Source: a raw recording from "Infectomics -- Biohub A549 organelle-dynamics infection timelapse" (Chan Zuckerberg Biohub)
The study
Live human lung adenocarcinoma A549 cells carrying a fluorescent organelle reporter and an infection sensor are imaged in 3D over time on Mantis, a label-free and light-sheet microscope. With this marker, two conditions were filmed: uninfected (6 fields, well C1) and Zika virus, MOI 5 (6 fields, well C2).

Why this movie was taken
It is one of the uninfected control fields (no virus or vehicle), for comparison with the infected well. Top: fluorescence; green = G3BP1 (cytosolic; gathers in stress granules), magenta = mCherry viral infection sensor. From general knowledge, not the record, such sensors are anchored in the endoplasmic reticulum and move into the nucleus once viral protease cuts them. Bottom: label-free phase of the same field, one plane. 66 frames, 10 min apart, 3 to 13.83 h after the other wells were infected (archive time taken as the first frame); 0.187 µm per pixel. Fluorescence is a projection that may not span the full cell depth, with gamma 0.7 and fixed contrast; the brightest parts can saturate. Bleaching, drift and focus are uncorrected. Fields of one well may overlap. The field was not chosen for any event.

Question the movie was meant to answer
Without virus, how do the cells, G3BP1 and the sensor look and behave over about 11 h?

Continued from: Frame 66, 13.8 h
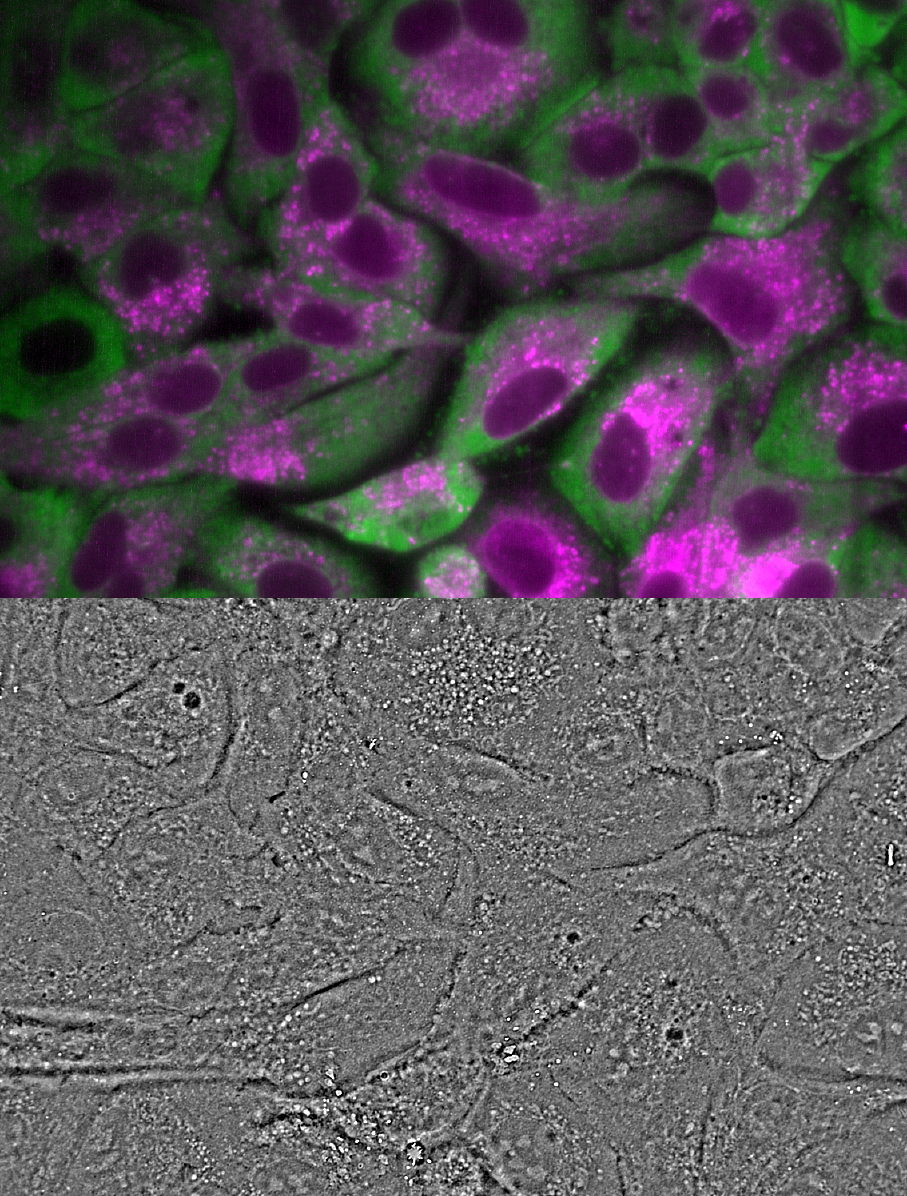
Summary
Uninfected A549 cells spread, crawl and divide while G3BP1 stays mostly dispersed in the cytosol and the sensor largely outside nuclei. Early on, a rounded cell and an adjoining pair, probably sisters, bleb strongly, then calm and flatten from about 4.5 h, probably as cortical tension falls and adhesion strengthens. One cell's two large G3BP1 bodies vanish by 3.3 h. Lamellae and processes then fill open substrate, and by 9.0 h the field is nearly continuous.

Cells divide throughout: at the right edge at 3.2–3.5 h, then at 7.5–7.8 h, 9.0–10.5 h and 11.8–13.5 h, the last including the very thin central cell. Two early divisions probably fail: the lower-left daughters rejoin at 4.5–4.8 h and the upper daughters at 5.3–5.8 h, leaving cells with more than one nucleus. At each well-resolved mitosis, G3BP1 enters the former nuclear region as the envelope breaks down, then is excluded as daughter nuclei re-form. Daughters inherit sensor puncta, probably lysosomes, sometimes unequally. Several cells gain vacuole-like bodies. Cells therefore change shape and cycle without activating either reporter.

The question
The movie answers clearly for this field and partly for the condition, since it is one of six fields from one well. Without virus, cells remain motile and proliferative, and no visible cell death was noted. G3BP1 is smooth and excluded from interphase nuclei at 5.8, 9.0, 11.7 and 13.8 h; the two bodies at 3.0 h, and faint specks that outlast them for a few hours, are the exception. Nuclear sensor, relative to nearby cytoplasm, falls from a median near 1.1 at 3–5 h to about 0.6 by 13–14 h, and daughters of tracked divisions return to their parents' level. In an infected field of the same experiment, some nuclei instead exceed their cytoplasm five-fold and many small G3BP1 granules appear, so the two states separate clearly. A related reporter likewise shows no nuclear rise in uninfected cells [PMC9640912]. Whole-field sensor steps at 5.3 and 8.3 h also occur in other fields and are instrumental. Frames at 7.5, 10.3 and 13.3 h show that mitosis mixes the reporters transiently, so infection scoring should exclude mitotic cells. Small granules in saturated cells cannot be excluded.

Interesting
First, the large G3BP1 bodies at 3.0 h disappear within 10–20 minutes. They could be reversible condensates raised by handling stress; they do not resemble the many small granules of infected cells. Confidence is moderate to low, because they could have left the imaged depth. Full-depth imaging with other stress-granule markers, a 1,6-hexanediol test and controlled handling would help.

Second, cytokinesis probably fails twice among about seventeen mitoses seen, both before 6 h. The upper cell still holds at least two nuclei around one sensor patch at 13.8 h, while neighbours divide. Early handling or imaging stress, or this line's normal error rate, could be responsible. Regression is likely in the upper cell, where separated chromosome plates and a closing gap were seen, and moderately likely in the lower-left one; any later arrest is a guess. Membrane and DNA labels, p53/p21 staining and longer tracking would test this.

Third, one nucleus folds twice beside the same neighbour, recovers without visible sensor entry, and its cell then divides at 9.8–10.0 h. It may be an elastic nucleus dragged past an obstacle, with too little damage to block mitosis. I am fairly sure of the folding and division, less of the cause. Lamin imaging, a soluble nuclear rupture reporter and myosin or LINC-complex inhibition would test it.

